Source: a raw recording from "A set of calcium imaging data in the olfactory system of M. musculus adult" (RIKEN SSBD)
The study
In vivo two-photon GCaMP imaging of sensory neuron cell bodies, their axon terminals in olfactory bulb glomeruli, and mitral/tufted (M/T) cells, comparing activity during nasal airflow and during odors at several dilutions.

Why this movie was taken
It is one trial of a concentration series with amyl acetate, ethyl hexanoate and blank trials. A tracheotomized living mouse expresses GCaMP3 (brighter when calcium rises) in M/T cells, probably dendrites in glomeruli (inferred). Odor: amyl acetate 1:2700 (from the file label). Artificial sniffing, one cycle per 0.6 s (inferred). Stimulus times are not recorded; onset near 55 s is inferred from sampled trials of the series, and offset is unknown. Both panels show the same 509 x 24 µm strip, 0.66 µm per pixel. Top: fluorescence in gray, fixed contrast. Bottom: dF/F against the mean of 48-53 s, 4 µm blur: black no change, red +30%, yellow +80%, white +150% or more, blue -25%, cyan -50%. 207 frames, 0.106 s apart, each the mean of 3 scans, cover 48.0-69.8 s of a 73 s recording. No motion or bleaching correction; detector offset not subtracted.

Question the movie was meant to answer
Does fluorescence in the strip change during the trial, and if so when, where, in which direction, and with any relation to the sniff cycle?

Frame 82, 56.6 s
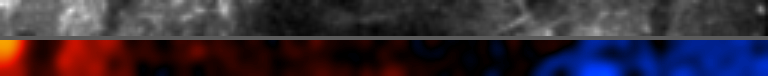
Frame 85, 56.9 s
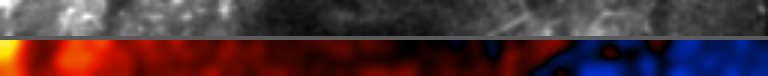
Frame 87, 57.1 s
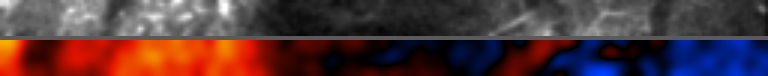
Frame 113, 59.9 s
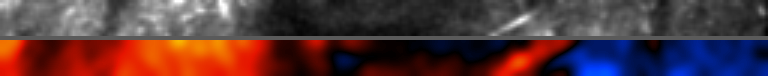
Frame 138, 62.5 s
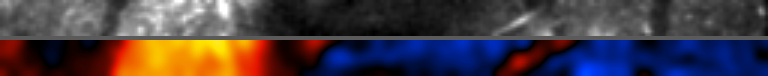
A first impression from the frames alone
Odor moves two nearby glomerular regions in opposite phase directions, turning a shared sniff rhythm into near alternation. Seen: before the odor both regions pulse almost together every 0.6 s. During it, the region beyond the gap shifts about 0.25 s later and the outermost tufts about 0.1 s earlier, so at 62.5 s one is near its peak while the other is near a trough. Similar shifts occur at 1:300. Established: odors can change the sniff phase of mitral and tufted output. Inference: opposite shifts under one airflow could arise from different receptor sensitivities plus inhibition. A further possibility is reciprocal inhibition, in which each region's burst helps end the other's. A phase code could then carry odor information even where mean calcium is steady.

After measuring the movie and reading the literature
Odor flips one glomerulus's sniff rhythm
In two of two amyl acetate trials in one mouse, one small region of the olfactory bulb changed to pulsing far out of step with its neighbour within each sniff; the cause was not tested, but its slow start and late end suggest excitation interrupted by inhibition on every sniff.

No test of cause was possible: inhibition was not blocked, and airflow, valve times and sensory input were not recorded. What follows is timing in five trials of one mouse.

Seen: before odor, the outermost tufts and region C beyond the gap pulse within about 27 ms of each other. During amyl acetate they are more than 90 degrees apart in 8 of 8 cycles at 1:2700 and 7 of 8 at 1:300, but in 0 of 24 cycles of the blank and two ethyl hexanoate trials. C moves by 250-264 ms, modulo the cycle, and the outer regions A and B by 65-108 ms the other way. Motion, saturation, display and 3-scan averaging do not produce this. Limits: the blank itself shows a 20-31 ms outer advance; C's rhythm fades and reappears displaced, without sliding; at 1:300 the separation drifts to 89 degrees, so alternation is partial.

Advance on excitation is not special: region E, excited by ethyl hexanoate, advances 105-113 ms in both trials, with larger transients than C. Slow indicator kinetics therefore cannot explain C's delay.

Inferred: C receives a slow excitation from which inhibition removes a piece on each sniff. In 2 of 2 trials C dips below baseline before rising, and ethyl hexanoate only suppresses it. In 2 of 2, the fall after each peak, 0.26-0.45 in all 14 earlier cycles, shrinks at the end of the response (to 0.20; to 0.11 and 0.03) while other regions keep pulsing. Against this: the trough disappears fully, and C exceeds its earlier peaks, only at 1:300; C's latency from the first change in the strip is similar at both dilutions (1.5 and 1.7 s), which a slow receptor response would also give. Inhibition inside C is not excluded.

The first reader's 'receptor sensitivity plus inhibition' remains plausible. Reciprocal inhibition is not supported: A stays 89-104 ms early after odor in 2 of 2 trials, with C's rhythm weak and near its baseline phase, and at 1:300 A advances while C is still below baseline. At 1:2700, however, A advances as C rises, and cycle-by-cycle correlations (0 of 16 significant, 7-8 cycles) are weak evidence. Phase coding under steady mean calcium was not tested.

Odor-evoked phase shifts are, from memory, the main claim of the probable source (Iwata et al. 2017), which I could not read. The nearest paper that I opened, PMC7378796, reports odor phase advance and early hyperpolarization; PMC12236928 reports suppression of late glomeruli by early ones. Possibly new is a strongly excited glomerulus near antiphase whose trough weakens before its response ends: two trials. Blocking local GABA-A receptors with airflow recorded would test it.

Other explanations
1. Low-sensitivity or slow receptor input giving late bursts (about 25%). For: late rise with similar latency at both dilutions, slow decay at the end. Against: dip below baseline first, 2 of 2; loss of the trough while the sniff continues. May coexist with the main reading. The test needed, sensory-axon imaging in this field, is not available.
2. Inhibition or depolarization block within C itself (about 10%): predicts a trough at inhalation; not separable here.
3. Reciprocal inhibition, each region's burst ending the other's (about 5%). Against: at 1:300 A is 75-79 ms early by 56.2-56.5 s, while C is still below baseline; A stays 89-104 ms early at 65.5-69.8 s in 2 of 2 trials, with C's rhythm weak and back near its baseline phase. Not decisive: at 1:2700 A's advance (-34 ms at 56.5 s, -87 at 56.8 s) develops as C rises, so the onset argument holds in 1 of 2 trials; and windows are 1.2 s wide. Cycle-to-cycle correlations: 0 of 16 significant (p 0.06-0.73, n = 7-8), a weak test. One-way inhibition of C by A is not excluded.
4. Larger transients with slow indicator (about 3%). Against: E under ethyl hexanoate has larger modulation (0.35) and advances by 105-113 ms, 2 of 2. Step contamination of the fits: a simulated unshifted rhythm on the real step moves by at most 15 ms.
5. Motion, scattered light, averaging or display (about 2%): checks.

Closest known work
Nearest opened: PMC7378796: putative mitral cells advance spikes in excitatory odor responses; putative tufted cells keep timing but show early hyperpolarization after inhalation. Same: odor-evoked sniff-phase shifts and sniff-locked inhibition. Differs: electrophysiology of single cells, no antiphase neighbouring glomeruli. 
PMC12236928 (opened): M/T cells of later-activated glomeruli are suppressed by earlier-activated ones, by optogenetic probing. Same: early-excited/late-suppressed contrast. Differs: no sustained antiphase rhythm or offset effect in passages read. 
PMC6597857 (passages): artificial inhalation imaging, inhalation-linked suppression, feedforward inhibition proposed for long-latency responses. 
PMC11908152 (passages): interglomerular inhibition and suppressed responses; sniff phase not in the passages read. 
PMC6397951 (passages): states that juxtaglomerular firing can shift phase with odor. PMC3610170 (opened): no match for phase terms. 
Left as possibly new: a strongly excited glomerulus moving to near antiphase, and its trough weakening before its response ends (2 trials).

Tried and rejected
Motion; saturation and repeated frames; display mapping; 3-scan averaging; slow indicator rise; step contamination at odor onset; blank drift, which accounts for 20-31 ms of the outer advance. Cycle-to-cycle coupling: 0 of 16 significant, underpowered. Gradual sliding of C's phase: not found. Withdrawn from my first draft: longer C delay at 1:300 as evidence for stronger inhibition, and 'C exceeds its peaks at offset' as a general claim (1 of 2). The blank is not stimulus-free: D and B rise by 70-90% from 55.2 s, unexplained; D and B still shift by only about 25 ms. Not possible here: unaveraged scans, airflow and valve traces, sensory-axon imaging, blocking inhibition.

